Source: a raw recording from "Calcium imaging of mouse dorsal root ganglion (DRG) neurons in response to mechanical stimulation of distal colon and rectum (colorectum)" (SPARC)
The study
The authors keep mouse dorsal root ganglia (DRG) connected to the colorectum ex vivo, in warm Krebs solution (32–34°C), and image whole ganglia while the colorectum is distended, sheared by flow or exposed to chemicals, to characterize colorectal afferents and locate them among the DRGs.

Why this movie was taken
It is one of many recordings covering ganglia, animals and stimuli, not chosen for what it shows. It films the L2 DRG of a male mouse (22.8 weeks, zymosan group). VGLUT2 sensory neurons express GCaMP6f (brighter when calcium rises); only a small share of them serve the colon. The file name indicates mucosal shear, fluid flow along the colorectal lining (20–30 ml/min in the record); onset times are not recorded. Top: widefield fluorescence, reduced in size. Bottom: the same field, aligned, showing each spot's rise over its baseline relative to its surroundings (black none, white 4%), lightly smoothed in space and time. It hides field-wide changes; focus shifts, movement or debris can also light it up, and rings or crescents are probably dust. 175 frames, 0–34.8 s, one kept in 12, so brief events can be missed. The record's frame rate and pixel size do not fit this file; scale unknown.

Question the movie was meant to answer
Do any neurons in this ganglion change their calcium signal during mucosal shear, and if so, where and when?

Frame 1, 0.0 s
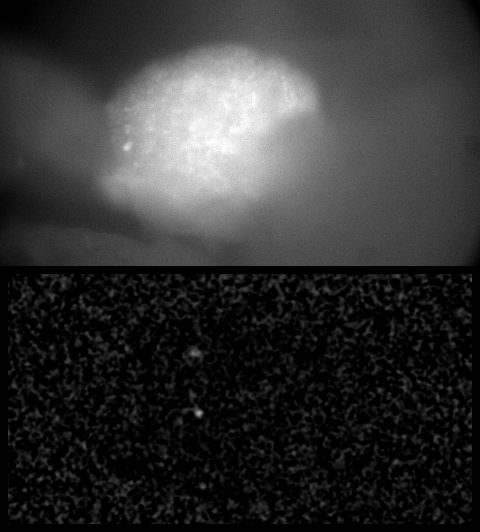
The L2 dorsal root ganglion packs together the cell bodies of sensory neurons, each with one axon branch reaching the periphery and the other the spinal cord. VGLUT2 neurons here carry GCaMP6f, and spikes arriving at a soma open voltage-gated calcium channels, so firing should appear as a fast brightening that fades as calcium is buffered and pumped out. The few neurons that serve the colon have endings in its wall; flow along the mucosa could deform these directly or act through epithelial mediators. The experiment asks which somata, if any, respond to that shear. In a zymosan-group animal, afferents may be sensitized, but one movie cannot test this.

Most of the ganglion is quiet relative to its surroundings. Its grainy glow is resting indicator fluorescence from crowded, overlapping somata, and the few brightest cells near one end show no matching rise, so they probably hold more indicator or a steadily higher calcium level. Two places inside the ganglion already sit above baseline: a compact, soma-like spot in the middle and a fainter, broader one near the upper margin. They may be neurons with ongoing activity or calcium still falling from earlier firing, though a focus shift remains possible. With shear onset unknown, neither can yet be called a response.

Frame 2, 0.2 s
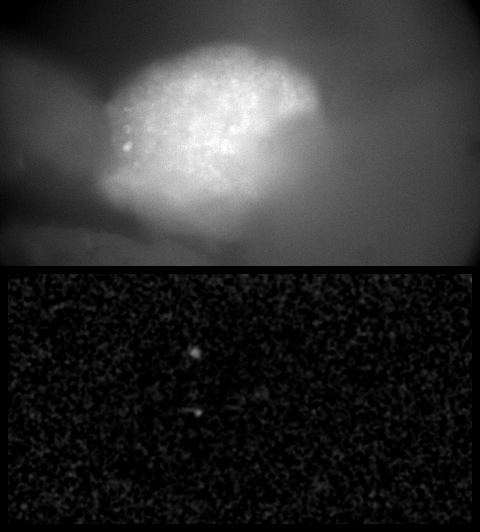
The middle neuron's calcium is falling, as expected if it fired just before filming began and buffering and pumps are now clearing the load. Its rise over its surroundings drops from about 3% to 2% within 0.2 s while the ganglion lies still, so movement is not the cause.

Near the upper margin, the broad spot persists and looks slightly more compact. The apparent brightening there is within the noise, and the first frame is grainier, so new calcium entry into that cell cannot be inferred. It is still a candidate neuron with raised calcium, and a slow focus change could look the same.

A thin streak beside the middle spot, already faint at 0.0 s, is now clearer. It could be that neuron's axon, but a crescent lies at the same place in another recording of this ganglion while the soma is silent, so the rim of a dust shadow is more likely.

The other somata show no distinct rise. Activity this early, before anything has visibly disturbed the tissue, cannot be tied to shear; ongoing firing explains it as well.

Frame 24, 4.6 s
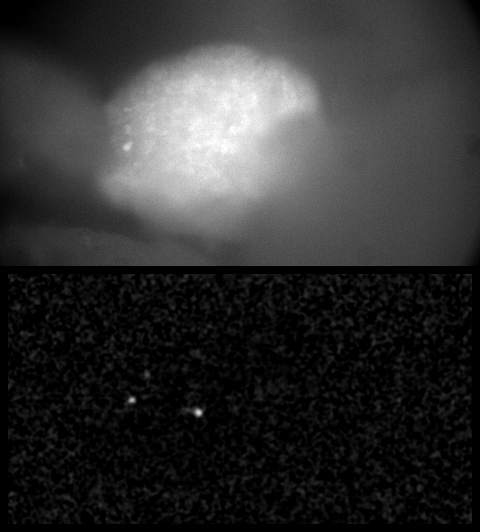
Four places now show activity, with different timing. The middle soma fires intermittently: its calcium signal had faded to near background by 1.0 s, returned at 2.2–2.6 s and was nearly gone at 3.2 s. It then climbed from 3.4 s to a larger peak at about 4.2 s and is already falling at 4.6 s. The ganglion lies still throughout, so movement does not create these changes; each rise probably reflects a short burst of spikes, cleared within about a second.

The upper-margin spot instead fades over about 4 s, several times more slowly than the middle cell. That could be sparse continued firing or unusually slow clearance, but a slow focus change looks similar, so it remains only a candidate neuron.

From 3.4 to 3.8 s, two previously quiet somata toward the end with the brightest resting cells joined in. The one farther inward levels off at once, at a rise of about 2%, while the one right beside the brightest cells keeps climbing to 4.6 s. These two and the middle cell all rise within about 0.4 s of each other, which could mean a shared input or chance. Nothing visibly disturbs the tissue at that moment, and the middle cell was active earlier, so this need not be shear-driven.

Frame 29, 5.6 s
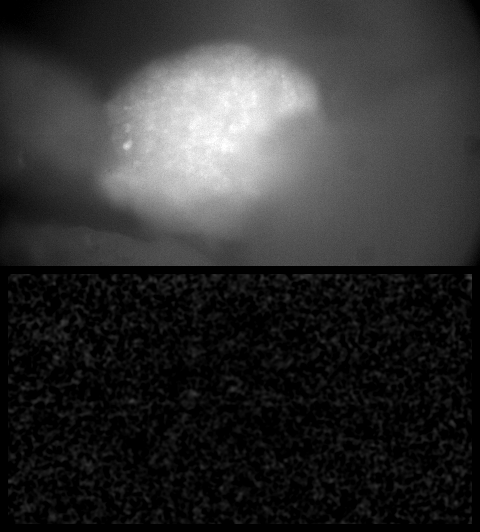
The active neurons return toward baseline together, as expected if firing stopped and calcium was cleared. The middle soma continues to fall from its 4.2 s peak and is lost by about 5.4 s. The soma beside the brightest resting cells falls from its 4.6 s peak to about a third in one second, leaving a trace at 5.6 s. The fainter soma farther inward holds until 5.0 s, then drops out. Decay over roughly a second suits GCaMP6f after a short burst, and no new soma joins.

The ganglion stays still until 5.4 s, after most of this fall has happened, so movement or refocusing is not needed to explain it. The near-simultaneous rise and fall of three cells could mean a common input came and went, but once is not enough to exclude coincidence.

At 5.6 s the ganglion makes its first small shift, and a faint dust ring beside the middle soma displaces with it. The side streak lies along that ring's edge, so it is unlikely to be an axon. All of this activity precedes the shift and still cannot be tied to shear.

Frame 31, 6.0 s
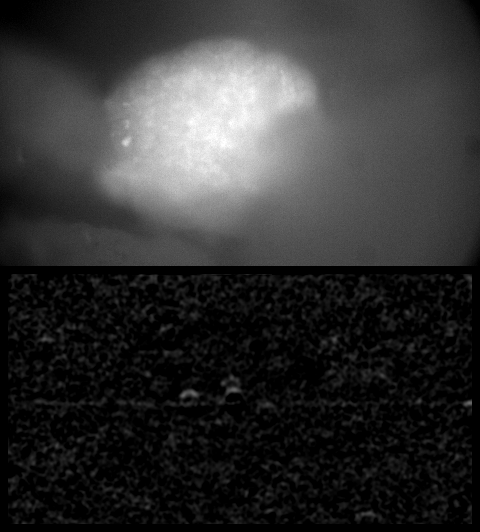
The ganglion as a whole is abruptly pulled, and no soma shows a convincing new calcium rise. After lying still for over five seconds, the brightest resting cells and the margin shift together toward the upper margin from 5.6 s, furthest at 6.0 s, as a passive tissue does when tugged. In another shear recording of this ganglion the tissue jumps the same way at about 4.6 s, and in a distension recording it is displaced in steps of increasing size. The pull therefore probably comes from the colon through the attached nerve and may mark the flow starting, although perfusion around the ganglion could also move it.

The two arcs that appear near the middle by 5.8 s are probably fixed dust shadows offset by alignment, since each is paired with a dark patch, unlike a filled, firing soma. The long streak crosses almost the whole field, beyond the ganglion, so it is a camera pattern; it is separate from the crescent beside the middle soma, which belongs to the dust ring. The middle cell's earlier bouts occurred while the tissue was still, so these motion artefacts do not explain them.

Only a trace shows at the soma just inward of the brightest resting cells at 6.0 s, too weak to call a response yet.

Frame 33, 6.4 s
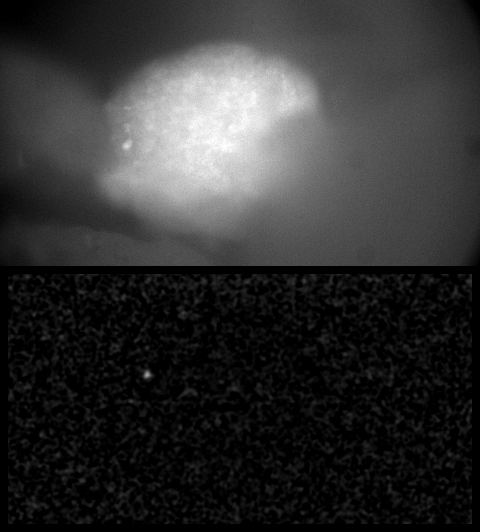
A single neuron now gives the most convincing calcium rise so far, probably from a burst of spikes. Its soma lies just inward of the brightest resting cells. It was barely above background at 6.0 s, was distinct by 6.2 s and brightened again by 6.4 s, a rise within GCaMP6f's speed. The signal is compact and filled, without the dark partner of the dust arcs. Its centre matches the fainter, inner soma that was active at 3.6–5.2 s, so this is very probably the same neuron firing again.

The ganglion moves back away from the upper margin by 6.2 s and then nearly stops. The arcs and long streak weaken as it returns, which supports their being motion effects, whereas this soma keeps brightening. A local focus change remains possible.

The rise starts about half a second after the ganglion was first pulled, a delay that would suit an afferent excited by flow if the pull marks its onset. However, the same cell had fired before the tissue moved, and no other soma clearly joins it, so spontaneous firing remains possible.

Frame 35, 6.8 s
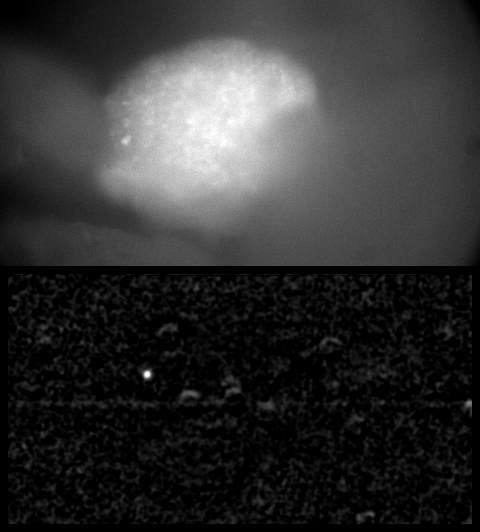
The neuron just inward of the brightest resting cells is probably still firing. Its calcium signal strengthens through 6.6 s, and by 6.8 s the soma's centre reaches the 4% display limit, so the true peak may be higher. The climb has now lasted more than half a second, longer than GCaMP6f usually needs to peak after a single spike. It therefore suggests a train of spikes, with calcium entering faster than the cell can buffer and pump it out.

The ganglion is pulled toward its upper margin again, slightly by 6.6 s and more by 6.8 s, and the dust arcs and streak return with it. This soma stays round, filled and in place within the aligned tissue, and its rise began before this pull, so motion is an unlikely cause. The pull could reflect colorectal movement that also excites the afferent, but that is a guess.

No other soma clearly joins, so the activity looks cell-specific; its link to shear remains untested.

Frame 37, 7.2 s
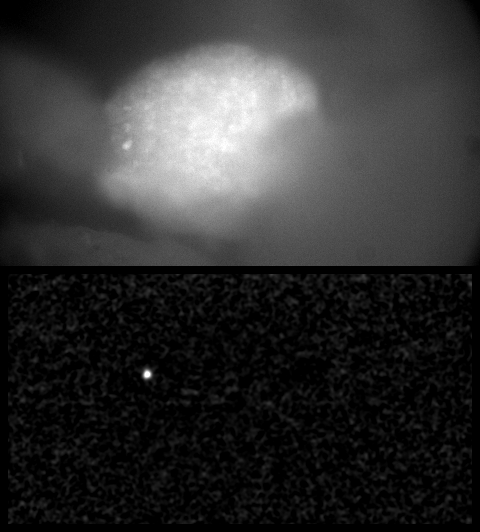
The neuron just inward of the brightest resting cells keeps its calcium high, and probably still climbing. Its soma stays above the 4% display limit through 7.2 s, with a slightly wider saturated core. A signal sustained about a second after it became distinct, with no decay, suggests continued spiking that keeps calcium entry at or above clearance. Spike number and peak size cannot be read from this.

The ganglion drops back from its upper margin by 7.0 s and then almost stops. The dust arcs and streak fade with that return, but this soma does not, so it is now well separated from the motion artefacts.

The two pulls, near 6.0 and 6.8 s, came and went within a fraction of a second. Colonic contractions usually last seconds, so pulsing perfusion or shear flow is a likelier cause, though two cycles are thin evidence. No other soma joins, so any drive reaches this neuron selectively, or it is firing spontaneously.

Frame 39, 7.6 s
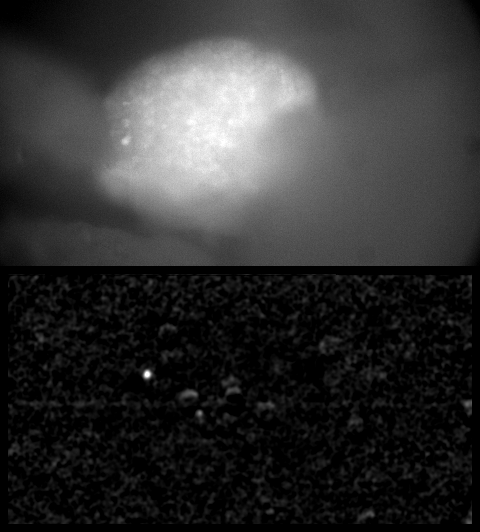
The neuron just inward of the brightest resting cells holds its calcium high, but the climb seems to have ended. Its soma stays above the display limit through 7.6 s with a core no wider than at 7.2 s. Calcium entry and clearance may now be balanced by continued spiking, or firing may have slowed with the indicator yet to fall.

A second neuron may be joining. A small, filled spot near the middle of the ganglion, barely visible at 7.4 s, is distinct at 7.6 s, fast enough for a spike-driven rise. However, it appears as the ganglion is pulled toward its upper margin again and the arcs and streak return, so it must outlast this pull to be convincing.

This third pull follows the others by roughly 0.8 s, strengthening the case for a rhythmic source such as a pulsing pump. The established neuron does not rise and fall with these pulls, so they are unlikely to create its signal.

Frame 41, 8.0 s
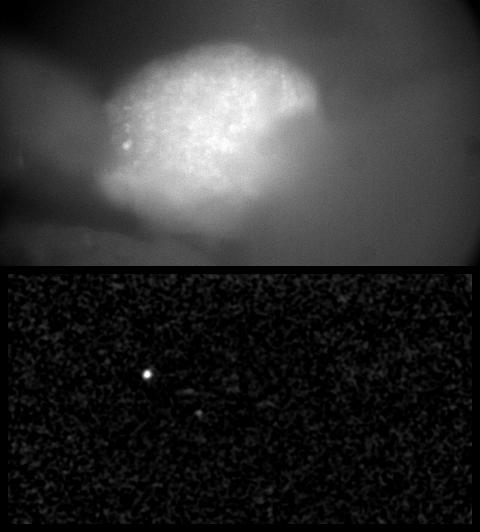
A second neuron now looks genuinely active. The small soma near the middle of the ganglion, first distinct at 7.6 s, stays in place and filled through 7.8 s as the ganglion drops back from its upper margin. It is still present, though dimmer, at 8.0 s when the tissue is nearly still. The dust arcs fade much more over the same interval, so motion alone is now a poorer explanation. Its small rise and early decline fit one or a few spikes, with calcium already being cleared. Its position matches the middle soma that fired before 5.4 s, so it is very probably that neuron resuming.

The neuron just inward of the brightest resting cells remains above the display limit. Nearly two seconds of elevation without decay favours continued spiking over a single burst ending near 7.6 s.

The two cells began over a second apart and differ in strength and duration. Afferents with different thresholds could respond to one stimulus this way, but both had also fired before the ganglion was first pulled, so independent firing fits as well; shear remains unproven as the cause.

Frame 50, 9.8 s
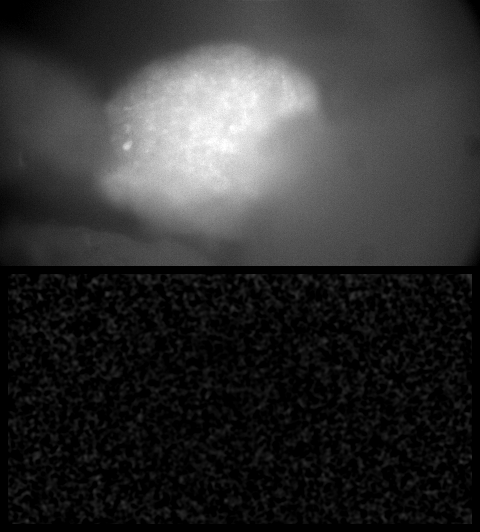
The first neuron has probably stopped firing, while the second fired once more before also going quiet. Just inward of the brightest resting cells, the first soma starts to dim by 8.6 s, is faint at 9.2 s and is lost by 9.6 s. Without new spikes, buffering and pumps would lower calcium in about this time, so continued firing probably held its long plateau.

The small middle soma instead brightens sharply between 8.4 and 8.6 s, holds to 8.8 s, then fades into background by 9.8 s. It rises as the dust arcs weaken and the first cell dims, so neither motion nor one focus shift explains both. The decline at 8.0 s was therefore a pause before renewed spiking.

The pulls do not stop with the firing. Further ones come at about 8.3, 9.0 and 9.6 s, each weaker than the first three, and the ganglion does not return to the position it held before 5.6 s. The source of the pulls is probably still running, so both cells fall silent without it stopping; adaptation of their endings or simple pauses in spontaneous firing would both fit.

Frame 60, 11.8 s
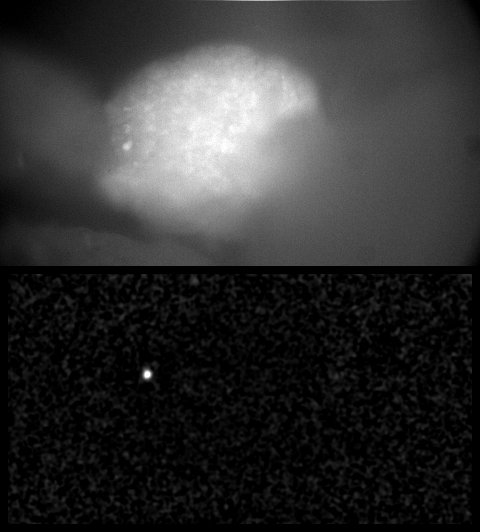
A single neuron near the end with the brightest resting cells is probably firing again after about a second of quiet. Its soma is at background through 10.2 s, faint at 10.8 s, clear by 11.2 s and above the 4% display limit by 11.8 s. A climb lasting about a second suggests repeated spikes adding calcium faster than it is cleared, rather than one spike. Its position matches the first neuron, so this is a second bout from the same cell, and it reaches about the same height as the first.

The ganglion is still tugged weakly, but by less than a fifth of the first pulls, and no dust arcs light up. Its sharpness does not change measurably, so neither motion nor refocusing explains the rise, and neighbouring resting cells do not brighten with it.

The middle soma stays silent, so the drive is selective. If the weak tugs mean that flow continues, the bout did not need a new flow onset; recurring bouts fit intermittent spontaneous firing as well as shear.

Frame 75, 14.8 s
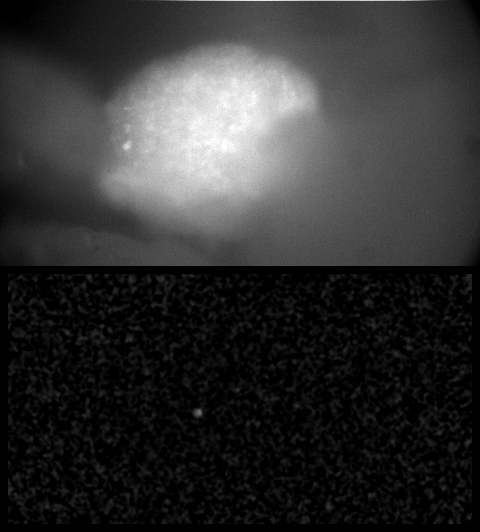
The first neuron has ended its second bout of firing, and a different neuron is starting as its calcium clears. Just inward of the brightest resting cells, the first soma stays bright through 13.2 s, dims by 13.8 s, is faint at 14.4 s and is gone by 14.8 s. As in the earlier bout, a plateau of roughly two seconds probably needed continued spikes, and the fall over about a second fits buffering and pumping once they stopped.

During that plateau a fourth soma may have fired weakly. A faint, broader spot between the middle soma and the upper-margin candidate shows at 12.0–13.0 s. Its rise is only about 1%, yet the same place lights up clearly in two other recordings of this ganglion, so a real neuron, perhaps deeper, is likely.

The new signal at 14.8 s is a small, filled soma near the middle of the ganglion, absent at 14.4 s. Its position matches the middle neuron, which probably fired a few more spikes. Pulls are now tiny and no dust arcs appear, so movement is an unlikely cause.

The middle cell also brightened as the first was fading near 8.6 s. Two such sequences could reflect an input reaching both endings at different times, or chance between independent rhythms; neither establishes shear.

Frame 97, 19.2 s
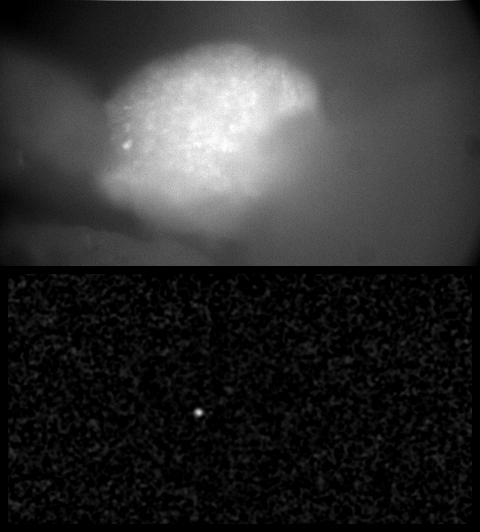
The middle neuron is firing in separate bouts, now independently of the first cell. Its rise at 14.8 s was brief: only a trace remains at 15.6 s, and the soma is at background from 16.2 to 17.8 s, as expected if a few spikes let in calcium that was then pumped out. The same spot returns by 18.4 s, dips slightly, and is brighter at 19.2 s, with its centre near the display limit. That stepwise build-up over about a second suggests two or more groups of spikes, and the matching position shows one recurring neuron.

The ganglion is still tugged rhythmically, every 0.6 to 0.8 s, but by less than a fifth of the first pulls and without visible dust arcs. The soma stays silent through many of these tugs, so motion is an unlikely cause of its signal.

The first neuron stays silent throughout, so this bout did not follow one of its own. That weakens the earlier hint of a recurring stimulus reaching both endings in sequence. The middle cell's irregular pauses fit intermittent spontaneous firing, though an uneven local stimulus in the colon could also produce them. No new soma joins, and shear remains unproven as the cause.

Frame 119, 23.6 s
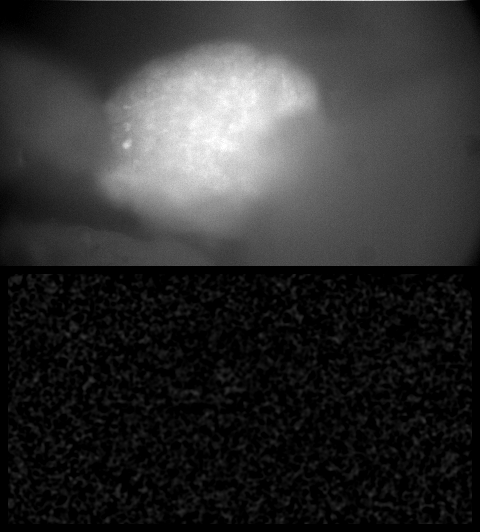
The neurons have gone quiet while the ganglion is still being tugged. The middle neuron stopped firing soon after 19.2 s, and no soma convincingly replaces it. Its signal falls from near the display limit to a third within 0.6 s and reaches background by about 20.6 s. So quick a loss suggests that few or no further spikes followed while buffering and pumps cleared the calcium. It stays at background through 23.6 s.

The first neuron, which paused for only about a second between its two long bouts, has now been silent for almost nine seconds. Because the tugs continue, its silence is unlikely to mean that their source stopped. Its ending may have adapted, or this may be a long gap in irregular spontaneous firing. Isolated spikes could also fall below this noise.

The tugs recur every 0.6 to 0.8 s and grow again from about 21 s, bringing faint streaks by 22.8 s and 23.6 s. These match the earlier motion pattern and are not firing cells, so movement alone is not enough to make either neuron light up.

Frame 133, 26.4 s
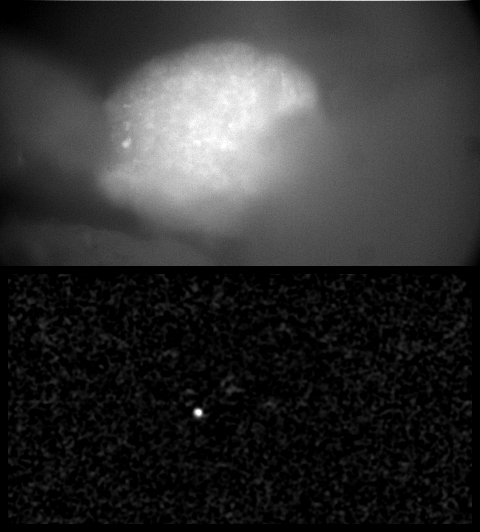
A neuron near the middle of the ganglion has abruptly fired, ending about six seconds of silence. Its soma is at background through 26.0 s, yet by 26.4 s it is round, filled and above the 4% display limit. The middle cell's bout near 19 s built up over about a second, so this rise in under half a second suggests a tight burst of spikes that loaded calcium quickly. Its position matches the middle neuron closely.

Just before, a small diffuse spot near the upper margin, toward the end away from the brightest resting cells, rises weakly from about 25.2 s, peaks at 25.8 s and fades by 26.8 s at the latest expected decay. It could be another neuron firing a few spikes out of focus, but it is faint and seen only once.

The rhythmic tugs continue and one falls at 26.4 s, bringing faint patches next to the middle soma. The soma is far brighter than they are and stayed dark during equally spaced tugs over the preceding seconds, so motion alone explains it poorly; a brief focus change remains possible until it is seen to persist or decay.

The first neuron stays silent, now for over eleven seconds. A burst after a long pause, well into continuing tugs, could be a sudden local stimulus in the colon or irregular spontaneous firing, so it does not identify shear.

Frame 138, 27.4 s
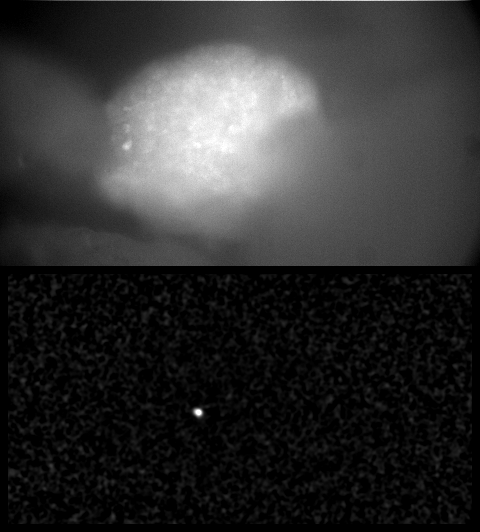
The middle neuron really did fire a strong burst, and its calcium is now starting to clear. Its soma brightens further from 26.4 to 26.6 s, with the widest saturated core at 26.6–26.8 s, then shrinks gradually through 27.4 s while its centre stays above the display limit. A rise within a few tenths of a second followed by a slower decline fits a brief, tight train of spikes, after which buffering and pumps outpace calcium entry. A few later spikes could still be slowing the fall, and the true peak is hidden by saturation.

The ganglion rocks slightly, and the faint patches beside the soma fade, return weakly near 27.0 s and fade again. The soma does not follow that rhythm and stays round and fixed in the tissue, which makes the motion, focus or drifting-particle explanations raised at 26.4 s much less likely.

No other soma joins and the first neuron stays silent, so the drive remains confined to one cell, with shear still unproven as the cause.

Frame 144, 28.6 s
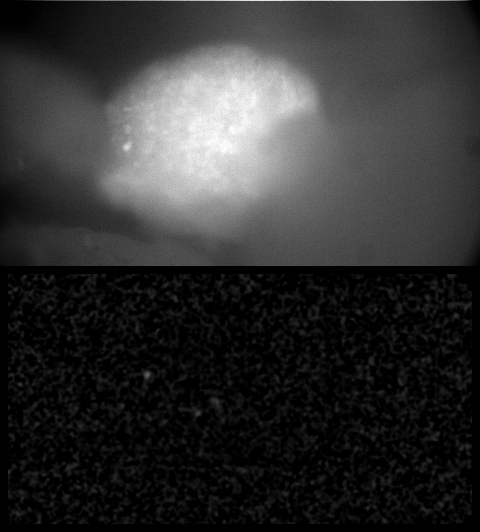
The middle neuron clears the calcium from its burst while weaker signals appear at two other places, and the tugging of the ganglion has stopped. The middle soma dims steadily from 27.6 s to a trace at 28.6 s, the smooth fall expected of buffering and pumping with little further firing.

The last rhythmic tug came at 27.0 s. After more than twenty seconds with one every 0.6 to 0.8 s, none has followed, and the ganglion is drifting back toward its original position. This probably marks the flow being switched off.

Beside the middle soma, a distinct neighbouring soma emerges at 28.0 s, is compact at 28.2–28.4 s and is nearly gone by 28.6 s. The ganglion is now still and no less sharp, and the spot is filled, so a few spikes in a separate neuron explain it better than dust or defocus.

Just inward of the brightest resting cells, a third spot is barely visible at 28.4 s and distinct at 28.6 s. Its position matches the first neuron, which would be resuming after about fourteen seconds of silence, but it must persist to be convincing. Two cells rising a second or so after the tugs end could be responding to flow stopping; independent firing fits equally well.

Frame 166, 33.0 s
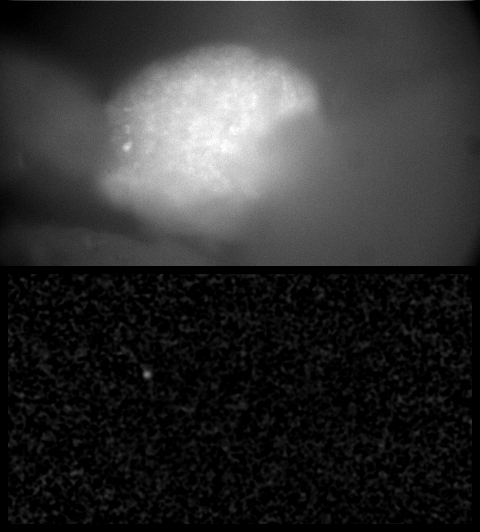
The first neuron has resumed firing in an otherwise still ganglion, and the middle neuron fired a brief burst in between. Just inward of the brightest resting cells, the first soma's signal peaks at about 29.0 s, is nearly gone by 29.6 s, returns at the same place by 31.6 s, is strongest at 32.2 s and is dimmer at 33.0 s. This match shows that the 28.6 s signal was a real, short discharge. The second rise probably reflects a larger spike burst, with clearance beginning to outpace calcium entry by 33.0 s, though it stays well below the two long plateaus.

The middle soma, near background at 29.4 s, rises from 29.8 s, peaks at 30.2–30.4 s at about the height of its 8.6 s bout, and fades by 31.0 s. The tissue is still, so this was a genuine burst; the faint streaks left at 30.8 s are dust rims. The possible fourth soma, between it and the upper-margin candidate, also brightens faintly near 30.0 s. The middle cell's neighbour does not return, so it has fired only once.

Both neurons are therefore active without any tugging, as they were before it began. The middle cell now leads, whereas it followed earlier; with no fixed order, independent intermittent firing looks more likely than one shared stimulus. A delayed effect of flow, or flow continuing without visible tugs, cannot be excluded.

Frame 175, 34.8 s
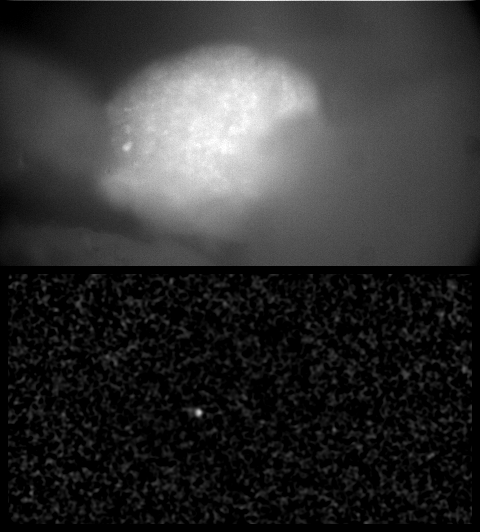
The middle neuron fires another burst as the first neuron falls silent. Just inward of the brightest resting cells, the first soma dims through 33.2 s and is gone by about 33.6 s, as expected once spiking stops and calcium is cleared. The middle soma is still at background at 33.6 s, distinct at 34.0 s and beyond the display limit by 34.4 s, so a tight group of spikes probably loaded it quickly. By 34.8 s it is dimmer, probably early clearance, though this last frame is noisier. The ganglion is still.

A faint tail beside this soma precedes the burst. It lies where the dust ring's edge falls whenever the ganglion is in its original position, so it is not an axon.

The middle cell has risen around the end of the first cell's activity three times, but it also fired without it, and five such endings among so many bouts would often meet by chance. By the end of the movie, two neurons are convincingly and repeatedly active in an otherwise mostly quiet ganglion. Both fired before the tugging of 5.6–27.0 s, during it and after it. If that tugging marks the flow, neither cell needed shear to fire, although the first cell's strongest bouts fell within it.

